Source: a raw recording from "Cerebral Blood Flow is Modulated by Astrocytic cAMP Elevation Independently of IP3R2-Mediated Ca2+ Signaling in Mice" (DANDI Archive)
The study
The authors ask whether a rise in cAMP in astrocytes, the cells that wrap the brain's blood vessels, changes vessel diameter, and whether this needs calcium release through the IP3 receptor type 2. bPAC, a bacterial enzyme that makes cAMP under blue light, was expressed in mouse cortical astrocytes by AAV.

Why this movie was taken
It is one of many raw recordings, not chosen for what it shows, and may be uneventful. Collected for comparison are bPAC and control mice, awake or anaesthetised, with different pulse lengths. This is an awake 11-week-old female bPAC mouse given 1 s of blue light at 18.9-19.9 s; an even flash then is light leaking into the camera. Somatosensory cortex is seen from above by one-photon macroscope. Left: fluorescence of Pink Flamindo in astrocytes, brighter when cAMP rises; vessels are dark, single cells unresolved. Right: smoothed change from the first 18 s (grey none, white brighter, black dimmer; ±21.1%). Frames average four raw frames, 0.8 s apart, 0-119.2 s. Blood volume, movement and bleaching also alter brightness; motion and bleaching are uncorrected. Scale unknown; the picture may be rotated or mirrored.

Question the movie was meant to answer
Does the astrocyte cAMP signal change after the blue-light pulse, and if so when, where and in which direction, and do the vessels change?

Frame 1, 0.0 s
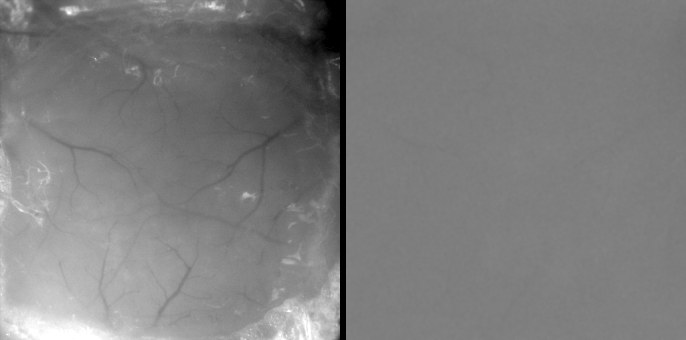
Astrocytes in the somatosensory cortex of this awake mouse are at rest, before the light pulse. Their fine processes fill the tissue between neurons, and their endfeet sheathe the blood vessels, which places them to influence the smooth muscle that sets arteriole diameter. In astrocytes generally, Gs-coupled receptors, such as those for noradrenaline, drive adenylyl cyclase to make cAMP, and phosphodiesterases break it down. Here bPAC bypasses the receptors: blue light should make the astrocytes produce cAMP directly, and the test is whether vessels then change calibre.

Pink Flamindo gives the cortex a diffuse glow, the pooled signal of many astrocytes. Its uneven brightness probably reflects expression, illumination and window quality as much as cAMP, so only change over time is informative. Branching surface vessels stand out dark because blood absorbs light and they lack the sensor; arteries and veins cannot be told apart with confidence.

The change map is almost uniformly grey, so cAMP signal sits close to its pre-pulse average. Faint dimmer lines follow a few large vessels, which could mean slightly more blood in them than average or a small brain shift. In an awake animal, such spontaneous fluctuations are the background any response must exceed.

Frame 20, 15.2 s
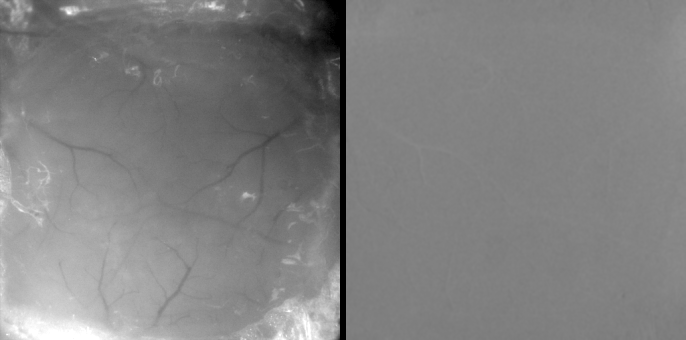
The astrocytes have not yet received blue light, so what varies here is the resting state of an awake cortex. Pink Flamindo signal stays near baseline for about 10 s, dipping by under 1% around 8 s, then lifts by roughly 1% across the field at 12.8 s, most at the margins, and remains marginally raised at 15.2 s. At the same time several surface vessels become paler than their average, first on both sides of the window, then mainly on one side.

A brief fall in blood volume explains this best: the vessels lose up to 7% of their contrast while fine bright structures elsewhere in the window stay equally sharp, so defocus alone is unlikely, although the brain also shifts very slightly. In other mice an inert fluorescent protein in cortex brightens by about 1% as running starts, because less blood covers it (PMC12119086). Arousal-related noradrenaline is a weaker candidate, since even 10 s of startling air puffs gave no significant astrocyte cAMP rise (PMC6981284). Any bPAC response must exceed this drift and outlast it.

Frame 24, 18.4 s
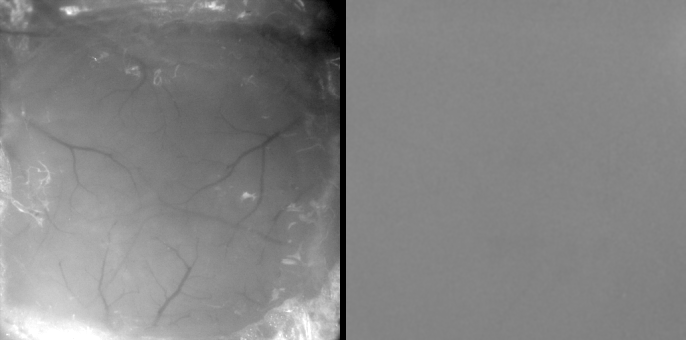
The astrocytes are still at rest just before the light pulse, and the small vessel signal of the last note does not last. The pale traces along the surface vessels have largely gone by 16.0 s, turn faintly dark along several branches at 16.8-17.6 s, and are barely detectable at 18.4 s. Pink Flamindo across the tissue wavers by only about a percent, highest at 16.0-16.8 s, with no patch of cortex standing out, so there is no sign of a sustained spontaneous cAMP rise.

A reversal within a second or two is too quick for astrocyte cAMP and fits blood returning to the surface vessels. The branches regain their contrast while fine bright structures around them keep the same sharpness, which is hard to explain by refocusing alone; slight movement may still contribute. The cortex therefore enters stimulation close to its baseline, with no lasting vessel change already under way.

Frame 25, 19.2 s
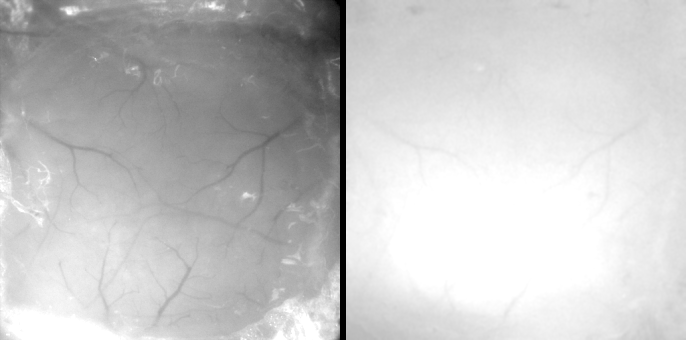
The astrocytes are now receiving blue light, so their bPAC should be switching on, but their cAMP response cannot be read cleanly. Light absorbed by bPAC's flavin starts conversion of ATP to cAMP within a fraction of a second. In hippocampal neurons, cAMP-gated currents driven by bPAC peaked about 1 s after a brief flash began and took about 10 s to fall by half (PMC8522238), so cAMP can outlast the pulse.

The whole field brightens at once by about 20%, which is largely leaking stimulation light: in a control mouse the same pulse adds about 13%. The excess is not even; it is strongest, at about 24%, in one broad area. That could be where most blue light falls, but Pink Flamindo may already be brightening there, and the two cannot be separated in this frame. Surface vessels brighten less than the tissue around them, plausibly because haemoglobin absorbs blue light, so their dark traces do not show dilation. Their calibre looks unchanged in the fluorescence view. Only signal that remains after the light goes off can be attributed to the astrocytes.

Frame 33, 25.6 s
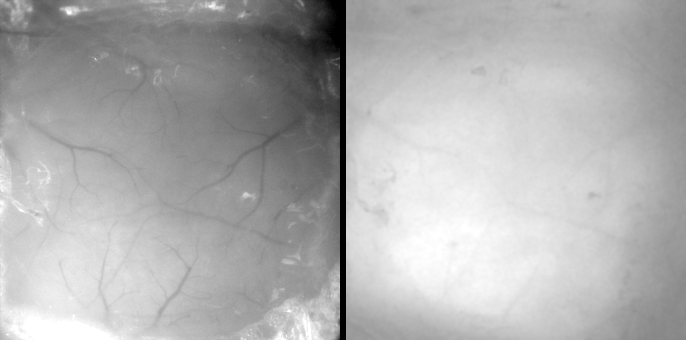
The astrocytes now very probably hold more cAMP than before the pulse, because Pink Flamindo stays well above baseline after the blue light ends. The 20.0 s frame probably still catches the tail of the flash: in a control mouse this frame is also about 4% up, then back to baseline by 20.8 s. From 20.8 s the excess here is the astrocytes' own, about 15% across the window, 20% in one broad area and 6-9% toward two margins. This pattern probably combines light dose with bPAC and sensor expression.

The signal then barely falls, from 15-16% at 20.8-22.4 s to 14.6% at 25.6 s. Residual bPAC activity may be balancing phosphodiesterases, or high cAMP may be flattening the sensor's response. Blue light transiently brightens R-GECO1, another mApple-based sensor (PMC3586699), but the control's prompt return to baseline argues against much of that here.

The vessels show no clear calibre change. Their traces mean that they brighten less than tissue, and they fluctuate from frame to frame rather than darkening steadily.

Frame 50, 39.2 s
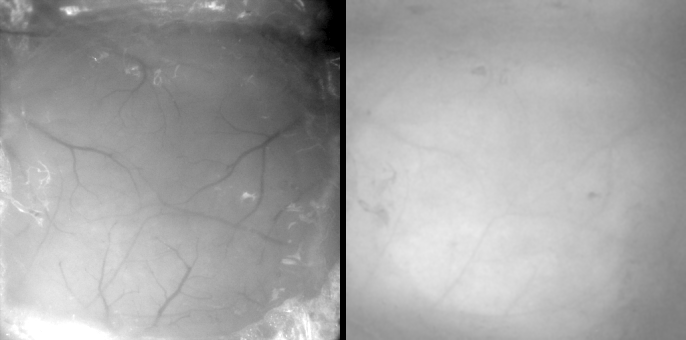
The astrocytes are probably clearing cAMP slowly: Pink Flamindo is still clearly above baseline about 19 s after the light ends. It holds near 15% through 28.8-29.6 s, drops to 13% by 31.2 s, recovers briefly around 37.6 s and reaches about 11% at 39.2 s. The same broad area stays highest, with no sign of a spreading wave. A control mouse shows no such excess after the same pulse, so neither leaking light nor a brief optical effect explains it. Phosphodiesterases outpacing residual bPAC activity would produce such a decay, and changing blood volume adds steps to it.

The vessels show that second influence. Branches across the window darken at 30.4-32.0 s just as the tissue drops, fade by 36.8-37.6 s as it recovers, and darken again at 39.2 s as it dims, which fits more blood absorbing light in both. One thin diagonal branch darkens most for its size at 34.4 and 39.2 s, but it rises and falls with the others and does not widen, so dilation there remains tentative.

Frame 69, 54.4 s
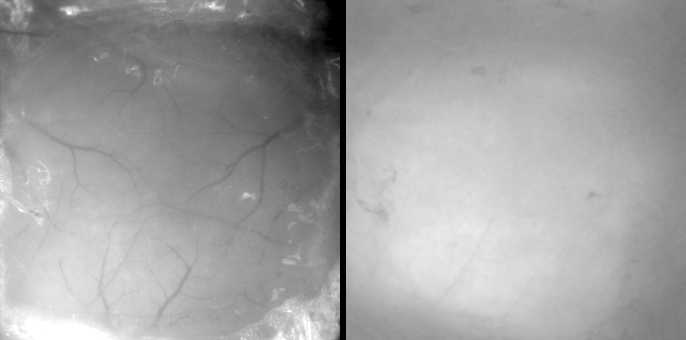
The astrocytes probably still hold extra cAMP about 34 s after the pulse. Pink Flamindo remains clearly above baseline across most of the window, highest in the same broad area, and at 54.4 s is about as strong as at 39.2 s. Swings of 2-3% ride on it: peaks at 42.4, 46.4 and 53.6 s, and troughs at 44.8 and 50.4-51.2 s. A fresh cAMP surge each time is unlikely with no further light.

The vessels offer a better explanation. Their dark traces nearly vanish at 45.6-46.4 s and 53.6 s, when the tissue is brightest, and are clearest at 44.0 and 48.8-49.6 s, shortly before it is dimmest. That slight lead suggests blood volume changing first in the surface vessels and then in the tissue beneath. A control mouse shows the same order, so it needs no bPAC.

The diagonal branch also comes and goes, almost disappearing at 46.4 s before returning, so sustained dilation now looks less likely; its visible calibre is unchanged.

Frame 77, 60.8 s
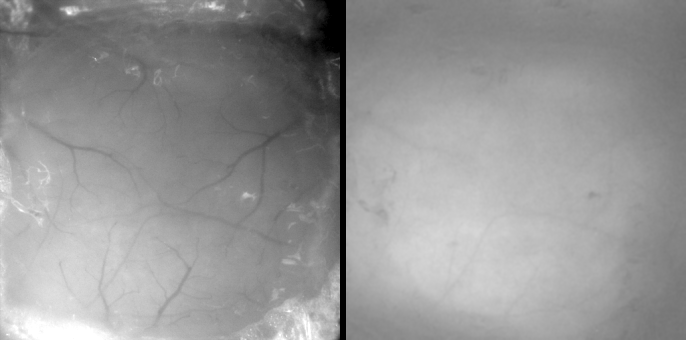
The astrocytes probably still hold extra cAMP about 41 s after the pulse: Pink Flamindo stays above baseline across most of the window, highest in the same broad area. The average excess has roughly halved since the first seconds after the light, to about 8%. It gets there unevenly, dipping at 55.2 s, recovering by 56.0-57.6 s, then falling to its lowest of this interval by 60.0-60.8 s.

The vessels again vary with the tissue. Several large branches stand out when the cortex dims at 55.2 and 60.0-60.8 s, and fade when it brightens at 56.0-57.6 s. That repeat strengthens the blood-volume explanation, since more haemoglobin would absorb light in both. Swings every few seconds are quick for classic vasomotion, near 0.1 Hz, so movement or arousal may contribute. Some of the latest fall may therefore be added blood rather than cAMP breakdown.

The diagonal branch and the branch connecting to it remain traceable, as before, and neither visibly widens, so sustained dilation remains unproven.

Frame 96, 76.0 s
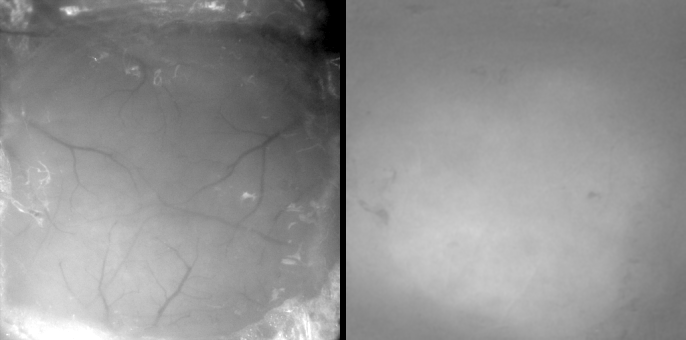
The astrocytes are probably still losing their extra cAMP, about 56 s after the pulse, but not everywhere at the same pace. Pink Flamindo falls to 67.2 s, rebounds at 68.8 s, and settles lower by 71.2-76.0 s. One margin is close to its pre-pulse level, and one flank of the window loses more than a third of its excess over this interval, while the broad, most responsive area loses under a tenth and the cortex on its other side hardly changes. A larger cAMP load, longer-lasting bPAC activity or slower local breakdown would explain the areas that hold on.

The vessels still swing with the tissue. They pale from 68.0 s as it rebounds, and again at 72.8 and 76.0 s when it is briefly brighter. The diagonal and connecting branches are faint by 68.8 s and do not return strongly. Over the interval the vessels do not darken, so added blood cannot explain the underlying fall, leaving cAMP breakdown or bleaching more likely. No calibre change is visible, and the case for sustained dilation weakens further.

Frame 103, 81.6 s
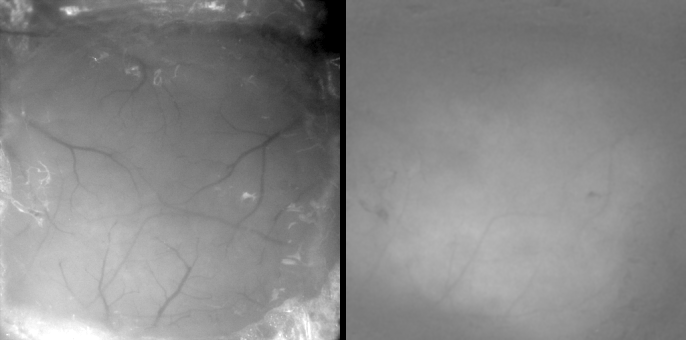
The astrocytes probably still hold some extra cAMP about 62 s after the pulse. Pink Flamindo remains about 8% above baseline in the same broad area, down from nearly 12% at 76.0 s, while the least responsive margin is now about 2% below its pre-pulse level. The fall is uneven, with a dip at 77.6-78.4 s and a near-complete recovery at 79.2 s before it drops again, so only the downward trend fits phosphodiesterases clearing cAMP.

The swings again look like blood. Branches across the window, including the diagonal one, darken at 77.6 s, fade sharply by 78.4 s, and darken again by 81.6 s. The tissue recovers 0.8 s after the vessels pale, and dims as they darken. Fine bright structures elsewhere keep their sharpness throughout, so a focus shift is a poor explanation, though one this quick may accompany a small movement of the animal. No branch visibly widens, and the astrocyte signal is not accompanied by a demonstrable change in calibre.

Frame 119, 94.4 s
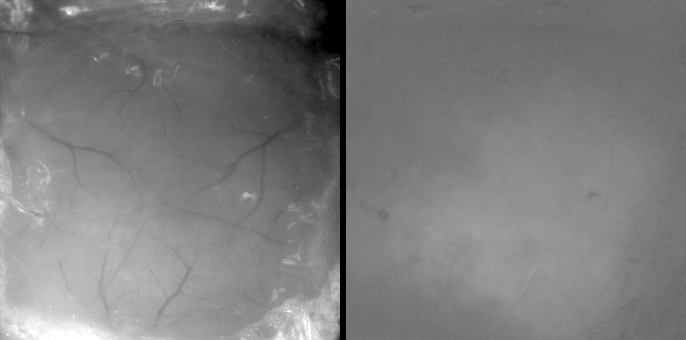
The astrocytes in the broad responsive area probably still hold a little extra cAMP about 75 s after the pulse, but the Pink Flamindo excess there is now only 3-4%. It holds at 84.0 s, declines, rebounds at 88.8-89.6 s with the vessels pale, and is lowest at 94.4 s. The area does not spread; it shrinks unevenly. One flank has sunk below its starting level, so the brightest remaining cortex lies farther toward the opposite side than before and looks patchier. Slower local clearance, or longer-lasting bPAC activity, could keep cAMP raised there; nothing here shows cAMP moving between cells.

The margins are about 3% below their pre-pulse level. Clearing bPAC-made cAMP should stop at baseline, and a control mouse has drifted by less than about 1% by this time, so added blood or stronger bleaching probably lowers the signal here. The raised area may therefore hold more cAMP than its signal suggests.

The diagonal and connecting branches fade by 84.0 s, partly return, and are barely traceable at 94.4 s. Vessel calibre does not visibly change.

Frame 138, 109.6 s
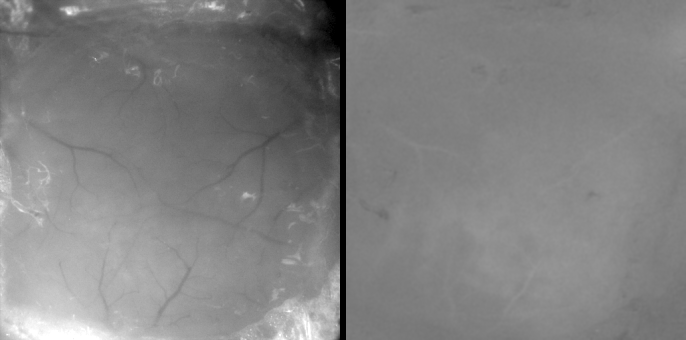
The astrocytes in the responsive area are probably nearing their resting cAMP level, about 87 s after the pulse. Pink Flamindo rises slightly at 95.2-96.0 s, then falls until by 107.2 s only a faint patch, about 1% above baseline, stands out. The margins lie 2-3% below their pre-pulse level, so bleaching or added blood still hides how much cAMP remains.

From 108.0 to 109.6 s the whole field brightens by about 2%. This is unlikely to be new bPAC output: there was no second light pulse, and the gain is largest in the cortex that responded least, flattening the earlier pattern. The large branches on both sides turn paler than baseline by 108.8 s, before the tissue peaks, much as at 12.8 s before stimulation. Fine bright structures keep their sharpness, so vessels briefly holding less blood explains this better than defocus, with a very slight brain shift alongside. An arousal-linked noradrenaline rise is unlikely to act this fast on cAMP. The pale traces could include a little constriction, but no vessel visibly changes calibre.

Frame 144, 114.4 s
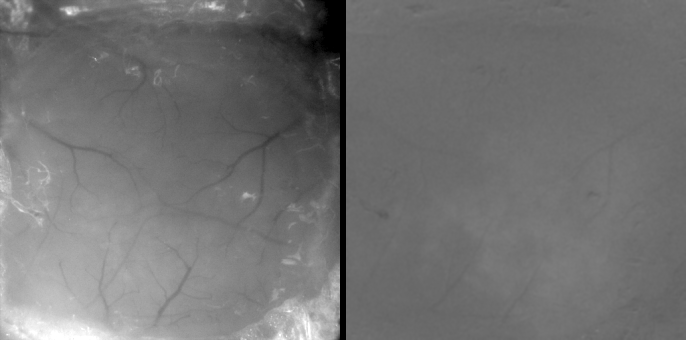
The brightening at 109.6 s does not last, so the astrocytes have probably not made a new, sustained load of cAMP. Pink Flamindo falls across the whole cortex over about 5 s, quickly to 112.0 s, pausing, then dropping again at 114.4 s to below its pre-pulse level. The responsive area remains slightly brighter than its surroundings but is itself now at or below baseline. That surviving contrast could be a small cAMP remainder or uneven bleaching.

The large vessels lose most of their pale traces by 110.4-111.2 s, and by 114.4 s the branches on both sides and the diagonal branch are faintly dark. Vessels regain contrast first and the tissue dims after them, while fine bright structures stay equally sharp. Blood refilling the cortex after a brief fall in volume fits this sequence, perhaps with a change in arousal or posture. No vessel visibly widens.

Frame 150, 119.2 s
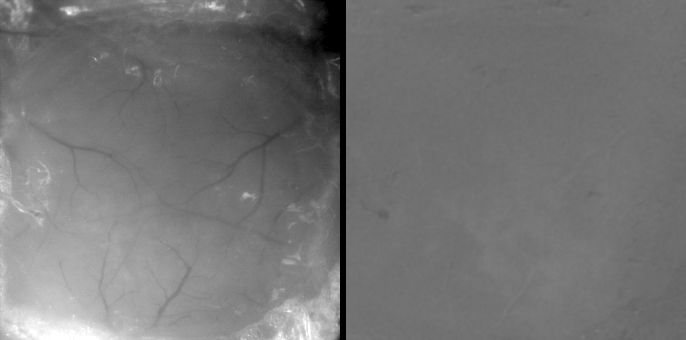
The astrocytes have probably returned close to resting cAMP about 99 s after the pulse. Pink Flamindo varies by only about a percent here and ends about 2% below its pre-pulse level, as it also does in a control mouse, so this deficit need not mean less cAMP than at rest. The responsive area is barely brighter than the margins, and any remaining cAMP cannot be separated from uneven bleaching.

The faintly dark vessel traces vanish by 116.0 s, and some turn faintly pale at 116.0-117.6 s before weakening again. This fits another small blood-volume swing and gives no sign that the refilling suggested last time continues.

Across the recording, the signal left once the flash has gone stays near 15% for about 10 s, halves by about 64 s and is gone about 90 s after the pulse, falling almost steadily rather than steeply at first. That fits bPAC-made cAMP cleared by phosphodiesterases working near their limit, or a sensor response flattened at high cAMP. It does not spread; the margins recover first and the most responsive area last. No vessel visibly changes calibre, although small changes could go unresolved at this magnification.

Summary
Astrocytes wrap cortical vessels with endfeet. Here bPAC makes cAMP in them under blue light, phosphodiesterases remove it, and Pink Flamindo reports its level. Before the pulse the sensor stayed near baseline, apart from a brief brightening of tissue with paling vessels at 12.8-15.2 s. At 19.2 s the whole field brightened, largely from leaking light, and some leak probably remains at 20.0 s. From 20.8 s a real excess remained, about 15% on average and 20% in one broad area. It held for about 10 s, then fell almost steadily: roughly half by 60.8 s, small and patchy at 94.4 s, and slightly below baseline by 119.2 s. It did not spread as a wave; the margins recovered first. Swings of 2-3%, including a field-wide brightening at 109.6 s, followed changes in vessel darkness by about a second and probably reflect blood volume. No vessel visibly changed calibre.

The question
The movie answers this partly. The astrocyte cAMP signal very probably rises: Pink Flamindo stays above baseline long after the light ends (25.6, 39.2 and 60.8 s), then returns over roughly 90 s. The rise covers most of the window but is strongest in one broad area. Its onset is hidden by the flash at 19.2 s, and drift and blood blur the return to rest. In a control mouse the flash vanishes by 20.8 s and leaves no excess, while another recording of this mouse and one of a second bPAC mouse show the same long response. Together these make bPAC the likely cause and a lasting optical effect unlikely. The vessels are not settled. Their darkness fluctuates by amounts seen before the pulse and in the control, and measured widths change by no more than about 5%, so a small dilation could be missed. Nothing here tests the IP3 receptor.

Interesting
First, the signal falls at a nearly constant rate over tens of seconds, whereas bPAC-driven cAMP currents in neurons halve in about 10 s (PMC8522238), although after a much shorter flash. Astrocyte phosphodiesterases may be saturated, or the sensor's response compressed by high cAMP; my confidence is moderate. Graded pulses, a phosphodiesterase blocker and a lower-affinity sensor would separate these.

Second, clearance is uneven. The margins reach half their early signal near 49 s and the most responsive area near 77-80 s, and by 94.4 s one flank has gone dark while the remaining patch lies toward the other side. Dose explains some of this, but the asymmetry suggests local differences in bPAC, phosphodiesterases or blood; my confidence is moderate. Mapping expression afterwards and correcting for haemoglobin would help.

Third, surface vessels pale about a second before the tissue brightens, before and after the pulse and in the control. Blood volume falling first at the surface would explain it, perhaps with movement, since an inert fluorescent protein also brightens at running onset (PMC12119086); I am fairly confident of blood, less of its trigger. The diagonal branch darkens most for its size at 30-67 s, but without widening. Haemoglobin imaging, movement tracking and two-photon diameter measurements would test both.

